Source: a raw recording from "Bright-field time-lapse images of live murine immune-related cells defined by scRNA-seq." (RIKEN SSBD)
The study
The depositors filmed single live mouse cells in bright field, then isolated each with an automated cell picker and profiled it by single-cell RNA sequencing, which gave its type. One set covers three cell lines (T cell, leukemia, hematopoietic progenitor); the other covers primary blood CD4+ T, CD8+ T and B cells.

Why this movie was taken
It is one of many single-cell recordings pairing label-free images with a sequencing-defined type; it was not chosen for any event. The cell at the crop centre was assigned to the leukemia line; the three lines were apparently imaged as a mixture (inferred from the file name). Any other cell in view is of unknown type. Greyscale transmitted light, 20x objective, one focal plane; brightness is optical contrast and depends on focus, not a reporter. 30 frames, 1 min apart, 0 to 29 min. Field 32 x 32 µm, enlarged 4x to 0.08 µm per pixel, fixed contrast, no frames dropped or averaged. The crop seems re-centred on the cell in each frame (inferred), so travel across the dish cannot be read and neighbours may shift because the crop moves. No treatment or stimulus is recorded; medium, temperature and substrate are unknown.

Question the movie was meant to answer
What do the shape, outline and internal texture of this cell look like over 29 min, and do they, or its contacts with anything else in view, change?

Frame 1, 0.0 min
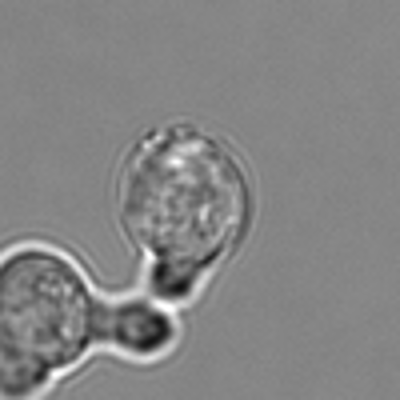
The central cell, assigned to the leukemia line, is a single leukocyte: a nucleus filling much of a small body, granular cytoplasm, and a contractile actin-myosin cortex beneath the membrane. In migrating leukocytes generally, actin polymerisation pushes the front outward while myosin II squeezes the rear into a stubby tail, the uropod, which often holds on to other cells. No stimulus is recorded, so the film probes how this cell's shape, texture and contacts behave unprompted, alongside its sequencing-defined type.

The cell already looks polarised. Its body, about 10 µm wide, has a faint, low-contrast edge, suggesting that it is spread thin against the substrate, and small ruffle-like irregularities line the end away from the neighbour. The opposite end narrows into a dark, bright-rimmed stub, probably thicker and rounder, as a uropod would be. One frame cannot show whether the cell is crawling.

The neighbour, of unknown type, carries a similar knob on a short neck, and the two protrusions meet or nearly meet. This could be uropod-to-uropod adhesion, chance proximity, or a remnant of an earlier division; the knob could also be a bleb. Mottled texture fills the central body, but no nuclear boundary is clear, and nothing suggests that the cell is dying.

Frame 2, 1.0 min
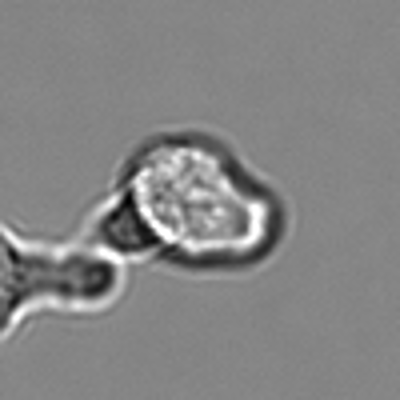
The cell remodels its cortex quickly while staying beside its neighbour. Within a minute the rounded body pushes out a broad, blunt lobe, with a shallow waist along one flank. The lobe lies roughly opposite the stub, as expected of a front opposite a uropod, but it is not yet leading the cell: judged against the stationary background, the cell shifts about 7 µm toward its stub side. It was probably towed or swung by the link, although passive drift is possible. Actin polymerisation could drive the lobe, or myosin-generated pressure could push cytoplasm forward as in a bleb; one interval cannot separate these.

The stub has broadened into a wedge and still meets or nearly meets the neighbour's protrusion although the cell has reoriented, which favours adhesion over chance proximity without proving it. The neighbour's knob has become less bulbous and its stalk longer, as pulling between the pair would do.

The body's rim has reversed contrast while the stub and neighbour have not, so the body probably changed height or tilted relative to them. This weakens my earlier suggestion that its faint edge meant thin spreading; it may simply have been near focus. The sharper texture is likewise not evidence of rearranged organelles.

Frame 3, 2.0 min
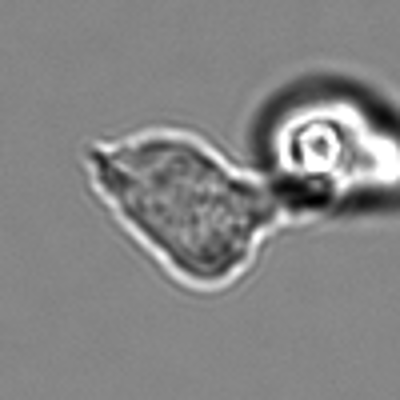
The two cells apparently remain coupled through their facing protrusions, but the one at the centre may no longer be the same cell. The central body now has a bright edge and grey granular interior, with its neck pointing toward a partner of opposite contrast. That is how the former neighbour looked and how it faced the former central cell. The simplest reading is that the crop switched cells; a single cell reversing its contrast and swinging around its partner within a minute is possible but less likely. The apparent loss of the stub and blunt lobe therefore cannot be read as remodelling, and the leukemia assignment is uncertain here.

If the pair is the same, its bodies now lie closer, and a short, dark neck joins or overlaps them, strengthening the case for adhesion. Actomyosin contraction could have shortened the link, or either cell could have crawled inward. The central cell tapers to a creased tip away from the contact, possibly a membrane fold or retracting edge. The partner's strong optical contrast suggests that it is rounded or raised above focus; its inner ring could be a bleb or vacuole.

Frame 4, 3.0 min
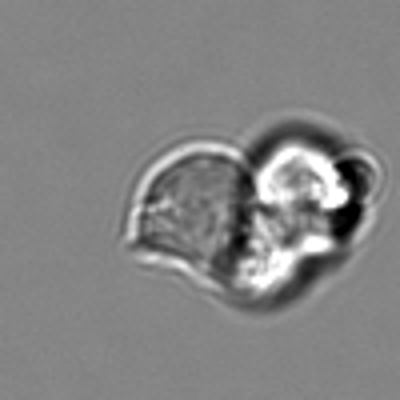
The two bodies have come together so that the partner now lies against, and probably over, the central cell's side of the link. The neck is hidden, and the bodies abut or overlap along a dark band nearly as long as the central body is tall. Broad adhesion spreading along the membranes could give this, but so could a raised partner swinging over the linked protrusions, which would leave the true contact as small as before. I favour overlap, because a thin-rimmed bulge shows beyond the partner's far side, finer than its refractile edge and unlike a part of that raised body. It is probably the end of one of the two protrusions, passing beneath or behind the partner.

The central body, if the same cell, has exchanged its creased tip for a smooth dome and one sharp corner. Meanwhile it travels about 7 µm toward that free side, so this end is probably the front of a crawling cell, with the contact at its rear; the partner has kept up with it.

The partner remains strongly refractile, but its inner ring has given way to irregular, folded contrast. Overlap makes cell boundaries unreliable, and neither engulfment nor fusion is shown.

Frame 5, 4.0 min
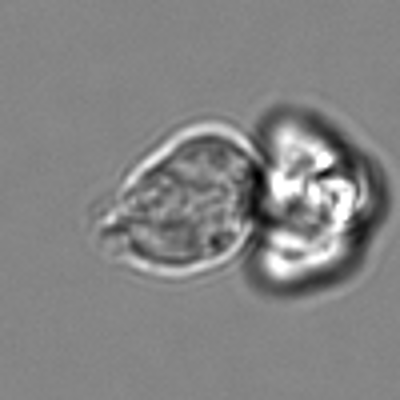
The central cell keeps advancing with its tapered end in front while the partner rides at its rear. It moves about 4-5 µm toward the small, frayed tip, so this end is more likely a crawling front, perhaps a ruffle seen edge-on, than a uropod or a retraction tail. Actin polymerisation there, with myosin contraction behind, would drive such movement in leukocytes [PMC7073024].

The dark interface is now roughly half its former length, and the central cell's bright rim curves inward beside it, leaving a notch between the bodies. Cortical tension could have rounded the cell and peeled the contact edges apart, but a change in overlap or tilt would look the same. The separate outlines argue against fusion or engulfment. The interior looks coarser, with a dark spot near the contact, possibly a vacuole or granule, though focus could contribute.

The partner's far-side bulge has thinned to an arc while its body looks clefted and multilobed. The arc stays about the same distance from the central body, as the end of a protrusion lying under the partner would; the clefts may be overlap as much as cortical contraction. A retracting bleb remains possible but is less likely.

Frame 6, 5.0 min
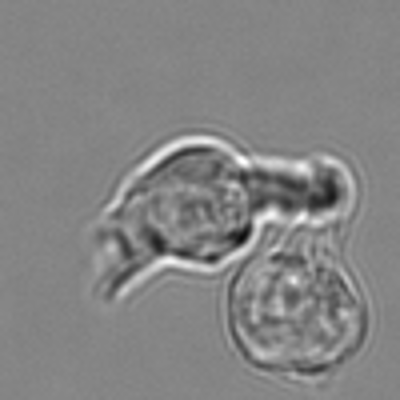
The partner has slid off the central cell's rear, exposing a stalk that was probably there already, while the central cell crawls on. The stalk and its terminal knob together reach about 8 µm from the body, and the knob lies almost where the partner's thin far-side arc was at 4 min, so the arc was probably this knob. Rapid extrusion of the stalk is still possible. A notch sets the knob off from the stalk, and its rim is finer, so it could belong to the partner.

The partner now lies beside the stalk as a rounded, finely granular body tapering toward it, joined by fine strands that could be membrane tethers, retraction fibres or folds at the edges of its own neck. Contact has therefore probably been confined to the stalk's end all along. The partner's strong refractility has gone, suggesting that it had been raised above focus.

The stalk resembles a uropod holding another cell. The opposite end has widened into a blurred, ruffle-like edge, and the cell has moved about 5 µm in that direction, so front and rear now agree with its travel.

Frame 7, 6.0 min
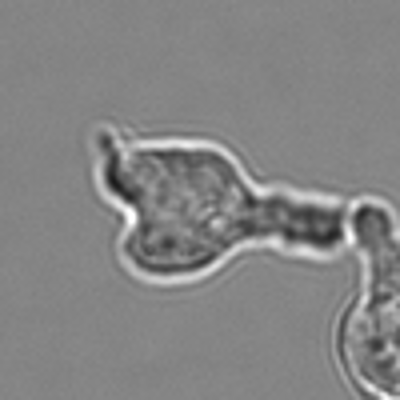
The two cells have drawn their bodies apart but remain in contact, or nearly so, at the tips of their protrusions. The partner has pulled out a narrow neck ending in a knob, and a bright boundary separates this knob from the central cell's stalk. The knob at 5 min was therefore probably the partner's, with the strands as the edges of its neck. The tip-to-tip arrangement at 0 min has returned, which favours lasting uropod-to-uropod adhesion and argues further against fusion, although a post-division link remains possible.

The central cell is crawling: it moves about 8 µm within this minute, mostly away from its partner, and the contact point moves about as far with it. The stalk is still about 8 µm long, and the body now tapers smoothly into it instead of meeting it at a shoulder. Tension along the link would do this, as the partner's body lags and moves in a different direction.

The free end, which is the leading end, has changed from a blurred edge into two lobes around a notch, one rounded and one narrow and finger-like. Competing protrusions or local cortical contraction could split a front this way.

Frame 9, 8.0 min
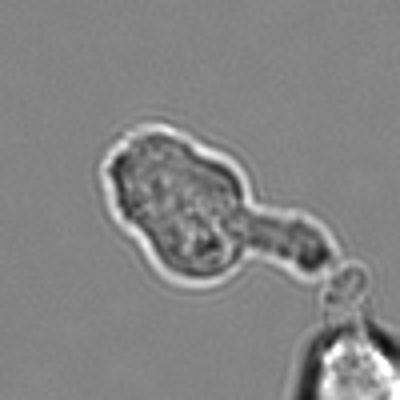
The central cell crawls away from its partner and tows it by the link, remodelling its front as it goes. It covers about 9 µm in each of these two minutes, almost straight along the line of the link, and the contact point follows by 9-11 µm. The partner's body is carried in the same general direction. A leukocyte pulling a load by its uropod would do this, so there probably is tension along the link, although the partner may also be crawling.

By 7 min the cell has resorbed the finger and notch and rounded up; by 8 min it has lengthened again, obliquely to the stalk. Cortical contraction followed by renewed protrusion would fit. The stalk stays 7-8 µm long and the body again meets it at a shoulder, so the rear holds its form under this load.

The stalk's end has bent toward the partner's shifted protrusion, and the tips still meet or nearly meet, which favours adhesion. The partner turned strongly refractile within a minute while the central cell did not, so it probably rounded or lifted, leaving its thin, pale protrusion lower down. Such rapid reversal weakens contrast as evidence for the crop switch I proposed at 2 min.

Coarse granules or vesicles persist near the stalk's base, but their identity is unknown.

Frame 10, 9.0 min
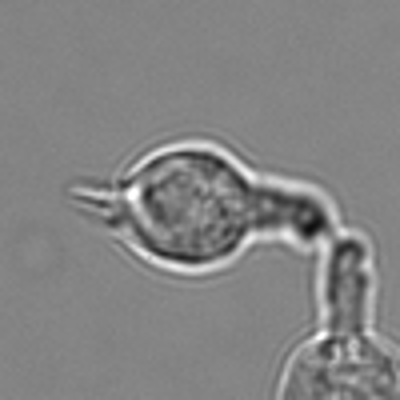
The central cell is still crawling away from its partner, led by a new, thin front while its body rounds. The elongated body has become nearly circular, about 10 µm across, and a narrow fan with spiky edges reaches about 5 µm beyond it, opposite the stalk. The cell has advanced about 8 µm in this direction, so the fan is probably a ruffled or folded actin-rich lamella with filopodium-like ribs. Retraction fibres would trail a cell rather than precede it, so they fit poorly.

The stalk keeps a compact dark inclusion near its tip, perhaps a granule, vesicle or fold. In migrating T cells, uropods hold endo-lysosomes [PMC13503823], which would fit.

The partner now shows a stalk of similar size, about 8 µm long; at 8 min only its pale, out-of-focus end was evident. Its body has lost its refractility, so it probably settled or flattened. The contact point has been carried forward as far as the cell itself. The stalks meet or nearly meet at a right angle, with a boundary between them, supporting a flexible but load-bearing adhesion rather than fusion.

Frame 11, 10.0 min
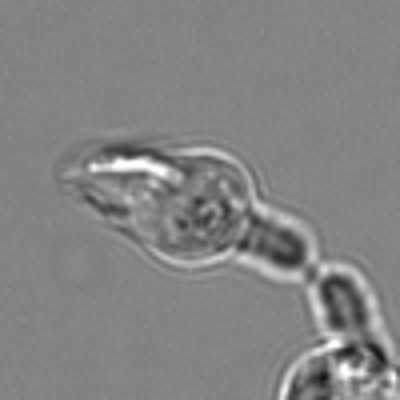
The two cells now look joined through a small dark bead, under 1 µm wide, where their stalk tips meet. This revives the post-division reading: sister cells can stay linked by a thin bridge with a midbody, and the two matched stalks would suit that. An adhesion patch between uropods or overlapping optical fringes could look the same, so I favour neither. The link has straightened from nearly a right angle, as mild pulling would do, but both stalks have shortened from 7-8 to 5-6 µm, so they probably contracted or fed cytoplasm back into the bodies.

At the opposite end, the narrow fan has become a broad, tapered front merging with the body. A strongly refractile ridge about 7 µm long is probably a raised ruffle or fold, supporting real protrusion over retraction fibres. Dark granules cluster in the rear half, leaving the front clearer. The compact inclusion has gone from the stalk tip, so it may have been a fold rather than an organelle.

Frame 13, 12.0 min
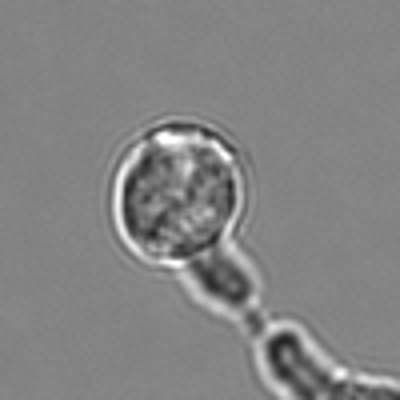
The central cell stops towing as its front collapses, while a thin connection to its partner holds and lengthens. Up to 11 min it still advances about 6 µm; by then the tapered front and refractile ridge have given way to a pear-shaped body with only a small wisp at its free end. A roughly 2 µm bulge beside the stalk base, probably a bleb pushed out by cortical contraction, is gone by 12 min. The body is then nearly round, about 10 µm across, and has slipped back about 3 µm toward the link. Losing its lamella would remove the traction that carried it forward. A refractile cap opposite the stalk is probably the folded remains of the front or a new ruffle.

The dark bead persists and has stretched into a slender connector between the stalk tips, now almost in line, as a tether under tension would be. This makes optical overlap less likely and moves me from neutral toward a post-division bridge with a midbody, though a membrane tether drawn out from an adhesion remains possible.

Coarse texture now fills the body, so the granules' rear clustering was transient or partly due to focus.

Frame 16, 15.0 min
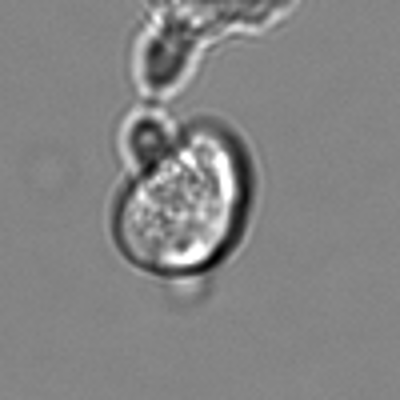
The pair stays linked while the central cell pivots about its rear and rebuilds its front. By 13 min a thin, ruffled fan has emerged where the refractile cap was, so that cap was more likely an incipient ruffle than remains of the old front. By 14 min the body has lengthened into a tapered lobe with a hazy margin, probably a raised lamella. The body shifts 4-5 µm in each minute while the connector stays within about 1 µm of its place, so the link acts as an anchor. Dark granules gather near the stalk base again, so rearward clustering may recur when the cell polarises, as cytoplasm moves forward.

At 15 min the stalk and partner lie on the opposite side of the central body. The crop has almost certainly switched cells: the connector has moved about 14 µm in the direction of the new front, as if the first cell set off and hauled the link behind it, and the trailing cell now lies at the centre. A single cell swinging half-way round would need far larger movements. If the crop also switched at 2 min, this is the cell filmed at the start. Its shorter stalk, refractile body and blurred far-end bulge cannot be read as the other cell's remodelling.

The connector has shortened slightly but its dark bead persists. Surviving these movements modestly favours a midbody bridge, without excluding an adhesive tether.

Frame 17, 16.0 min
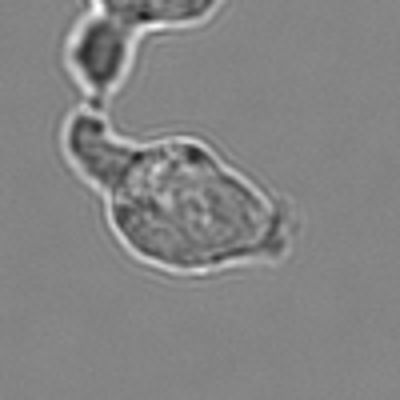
The central cell has changed from a compact, rounded body into an elongated, polarised one and started to crawl, with its link to the partner intact. The pair keeps the arrangement it had at 15 min, so this is probably the same cell changing shape rather than another crop switch. It has moved about 7 µm toward its tapered end, and the connector has followed by only 3 µm, so the body swings out before the link is drawn along. The body has lost its strong refractility, as settling or tilting combined with protrusion at the front would produce.

The small, hazy lip at its leading tip is probably a ruffle, but it points in a different direction from the blurred bulge at 15 min. Either the front was rebuilt or the whole cell turned.

The stalk has changed from a short knob to a broader, bent column about 5-6 µm long, so its earlier shortness may have been partly tilt. Coarser texture lies toward the stalk and smoother cytoplasm toward the front, again consistent with rearward organelle clustering.

The connector and its dark bead persist through this change, so both a midbody bridge and a durable adhesive tether remain possible.

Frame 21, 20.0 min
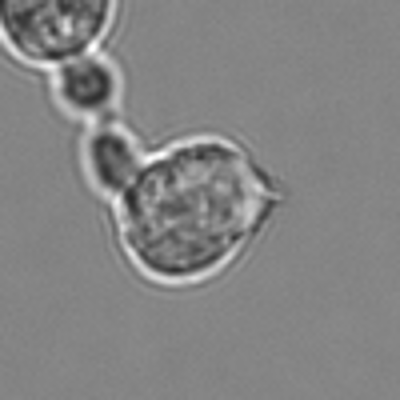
The central cell first crawls forward, hauling the link, and then loses ground, rebuilding its front throughout while the stalk endures. By 17 min it has moved about 8 µm in the direction its tapered front pointed, and the connector follows as far; that front has meanwhile collapsed into a blunt body with a refractile fold. By 18 min it gains another 4 µm directly away from the partner, and a smooth, creased lobe extends opposite the stalk. A curved boundary sets the lobe off from the granular body, as an organelle-poor lamella would be. Within another minute it has given way to a narrow, folded projection in a different direction, and by 20 min only a short cone with a fine spike remains.

Over these last two minutes the body slips 5-6 µm per minute partly back toward the partner, so forward progress ends when the broad front is lost. Actin-driven protrusion alternating with cortical contraction fits this.

The stalk straightens to 6-7 µm at 17 min, then shortens to about 5 µm. The partner's protrusion changes from a taper to a round knob pinched at its base, suggesting less pull along the link and local cortical constriction.

The tiny connector remains throughout, though its bead looks fainter at 20 min. Its persistence still does not separate a midbody bridge from an adhesive tether.

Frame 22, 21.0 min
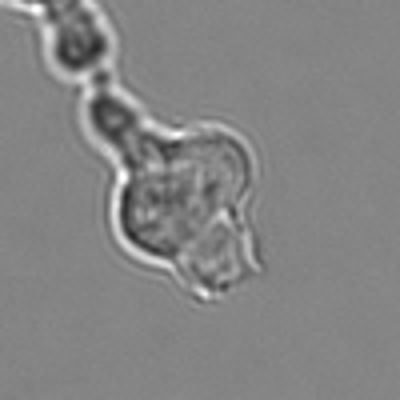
The central cell drops its cone and spike and extends a new front almost opposite the stalk. The side that carried the cone is now a smooth, rounded shoulder, while a squared, thin-edged sheet about 6 µm wide emerges around the cell margin, with creases inside and a sharp corner. This is probably an actin-rich lamella with ruffled or folded edges; its ridges and corner fit a bleb poorly.

Front and rear now lie nearly in line, and the link looks more tensed. The stalk lengthens from about 5 to 6-7 µm, and its pinched base opens into a funnel continuous with the body. The partner's round knob likewise becomes the end of a longer neck as its body moves away. Pulling by both cells would explain this, though cytoplasm flowing into the stalks could contribute.

The connector's bead is distinct again, so its faintness at 20 min was probably focus or tilt rather than loss. It holds as the stalks extend, as either a midbody bridge or a strong adhesive tether could.

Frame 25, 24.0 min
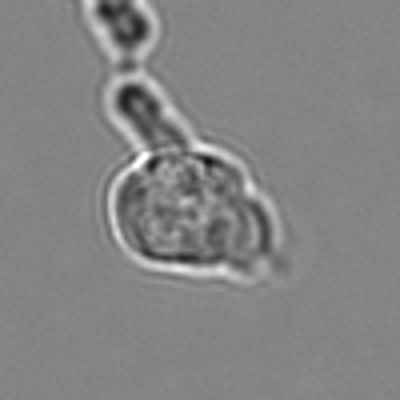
The linked cell is carried back and forth along its link while it cycles its front again. By 22 min the thin sheet has crumpled into a small, folded tip with a spike, and the body has tapered toward it, as if cytoplasm flowed forward while the lamella folded back. By 23 min, with only a short frill left, the cell has been shifted about 12 µm, mostly toward the partner, and by 24 min it has gone about 9 µm back. The connector shares both moves. Pulling by the partner and then by this cell would explain it, although passive drift of the pair could contribute.

At 24 min the body is broader across the stalk's axis, with a curved ridge and hazy tip to one side, probably a raised ruffle starting a front in a new direction.

The stalk's funnel-like base has become a sharp shoulder, which a contractile cortical ring could produce, although the body overlying the stalk would look similar. The stalk shortens to about 4-5 µm at 23 min, as it would while the body is moved toward the partner, and returns to about 6 µm. The connector's bead is faint at 22 min and clear again afterwards, and the connector grows from about 1 to 2 µm, so it yields only slightly. Its identity remains unresolved.

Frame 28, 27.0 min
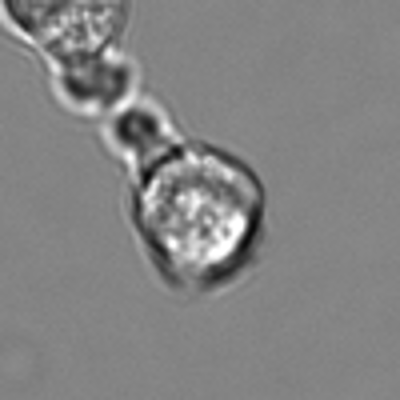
The central cell is hauled toward its partner rear first as it tries and abandons another front. By 25 min the curved ridge beside its stalk has become a smooth, round lobe about 4 µm across, more like a pressure-driven bleb or blunt pseudopod than an actin ruffle. By 26 min the lobe is gone, and the body tapers into the stalk at one end and into a blunt, frayed tip at the other. In that minute, and again in the next, the cell moves 9-12 µm, largely toward the partner, and the junction moves in the same sense. The partner is therefore probably crawling and towing it; the taper into the stalk fits such a pull, although drift of the pair could add to it.

At 27 min the body is compact and strongly refractile, while the stalk keeps its contrast, so the body has probably risen or tilted. The stalk has shortened from about 6 to 4-5 µm, and the partner's is now a squat knob with its body close behind, consistent with contraction or a momentary slackening of the link.

The connector's bead, clear at 25 min, is already unresolved at 26 min, and by 27 min the knobs nearly abut. It may have shortened or been hidden by their bright edges; the cells show no separation.

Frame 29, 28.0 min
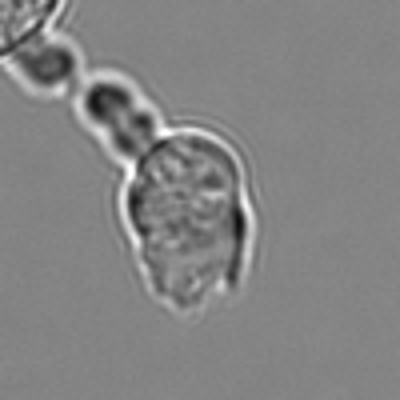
The central cell stretches out along the axis of its link, with its free end pointing away from the partner, but it does not gain ground in that direction. The body lengthens from about 11 to 14 µm and loses its strong refractility, as a raised, rounded cell would when it settles and protrudes. The cell as a whole moves about 9 µm, partly sideways and partly toward the partner, and the junction moves with it. Towing by the partner could therefore have stretched the body as much as protrusion did.

The free end looks smoother than the granular part behind it and has a scalloped edge, with a notch beside a dark ridge along one flank. This is probably a folded, actin-rich lamella, though the ridge could be a fold left by the rounded cortex.

The stalk regains about 6-7 µm and develops a slight waist between its terminal knob and its base, as tension or local cortical constriction would produce. The partner's body has moved off its knob, exposing more neck, so the shortening I described at 27 min was brief and probably partly tilt. A narrow grey gap separates the knobs, but no distinct bead is resolved. Their continued alignment and shared movement suggest that they remain linked, without identifying the link.

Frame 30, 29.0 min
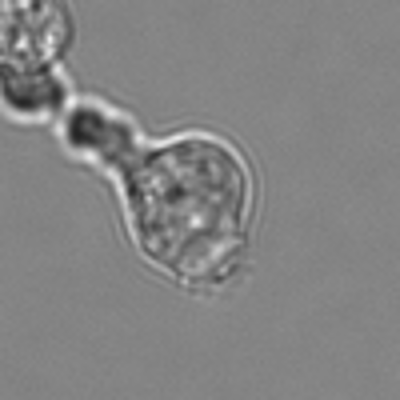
The central cell pulls in its free end as the pair continues to shift toward the partner's side, while its stalk and link outlast yet another cycle. The body shortens from about 14 to 12 µm. The scalloped end and dark flank ridge give way to a smooth, lens-shaped area edged by a small frill with fine spikes, probably a lamella folding back as the cortex contracts.

The stalk stays about 6 µm long, but its waist and sharp shoulder on one side have opened into a funnel continuous with the body. Cytoplasm may be shared between the two, or the body may simply overlie the stalk less. The cell moves about 5 µm, mostly toward the partner, and the junction about 4 µm, slower than before. The partner's body has closed in behind its knob, so the pull has probably eased.

A short grey neck still spans the knobs, without a resolvable bead. Over 29 min the fronts were transient and the link durable enough to carry the pair in either direction. Neither separation nor fusion is shown, and a midbody bridge and an adhesive tether both remain possible. If the crop switched twice, the last 15 min show the cell filmed at the start, but which of the two was sequenced cannot be confirmed here.

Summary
Each cell pairs a restless, probably actin-driven front with a longer-lived stalk that resembles a uropod and faces a partner. At 0 min the protrusions already meet or nearly meet. At 3-4 min the bodies press together or, more likely, overlap; by 6 min only tip-to-tip contact shows. Neither fusion nor engulfment is shown. A small dark bead marks the connector from 10 min, dims at 20 and 22 min, and is unresolved from 26 min; a short grey neck remains at 29 min.

The link carries the pair. Judged against the stationary background, the central cell crawls away from its partner at about 8-9 µm/min from 5 to 9 min, and the contact point follows. It slows at 10 min and slips back at 12 min. The cell at the centre from 15 min moves out at 4-8 µm/min until 18 min, slips back, and from 25 min is drawn toward its partner's side at 5-12 µm/min. Lamellae, ruffles and blunt lobes come and go within 1-3 min throughout, probably by protrusion alternating with myosin-driven contraction. The crop probably switched to the partner near 2 min and almost certainly switched at 15 min, which would return it to the first cell.

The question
Partly answered. The outline changes clearly, from round to pear-shaped, tapered or lobed, with a stalk toward the partner (0, 5, 10, 21 and 29 min). The interior stays granular, with no clear nuclear boundary. Dark granules sometimes gather near the stalk base while the front looks smoother (10, 14, 16 min), but focus and tilt also alter texture. Contact changes from touching protrusions, through close apposition or overlap (3-4 min), to a narrow connector (clear at 10 and 25 min), without visible separation. The frames at 0-1 and 15-29 min probably show one cell and those at 2-14 min its partner; the movie cannot confirm which was sequenced as leukemia.

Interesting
1. The beaded connector could be a midbody bridge between sister cells or an adhesive tether. I favour neither. Its bead and the matched stalks suit a bridge, and in HeLa cells daughters pull on theirs and tension delays abscission [PMC9730121]. But T-cell uropods can also hold another cell for over 20 min while moving [PMC2965768], and a solitary leukemia-line cell in this dataset forms a similar stalk at its rear, so a stalk needs no sister. Imaging from mitosis, with tubulin and MKLP1, would test this. Dye transfer across the link would help, although a late bridge may already be sealed.

2. The pair seems to play tug-of-war: the cell with the broad front gains ground, and the other is towed rear first. I am fairly confident that the link bears load at 5-9 min, less so of the later reversals, because passive drift could add to them; a round cell from a plate of the same number drifted as fast, though steadily in one direction. Laser-cutting the link should make the stalks recoil and free both cells. Labelled actin, myosin II and ERM proteins would test the uropod identity.

3. Granules recur near the stalk base as the front elongates, possibly because organelles move rearward during polarisation, as endo-lysosomes do in crawling T cells [PMC13503823]. Confidence is low, since focus contributes. Confocal stacks with labelled nucleus, mitochondria and lysosomes would test it.

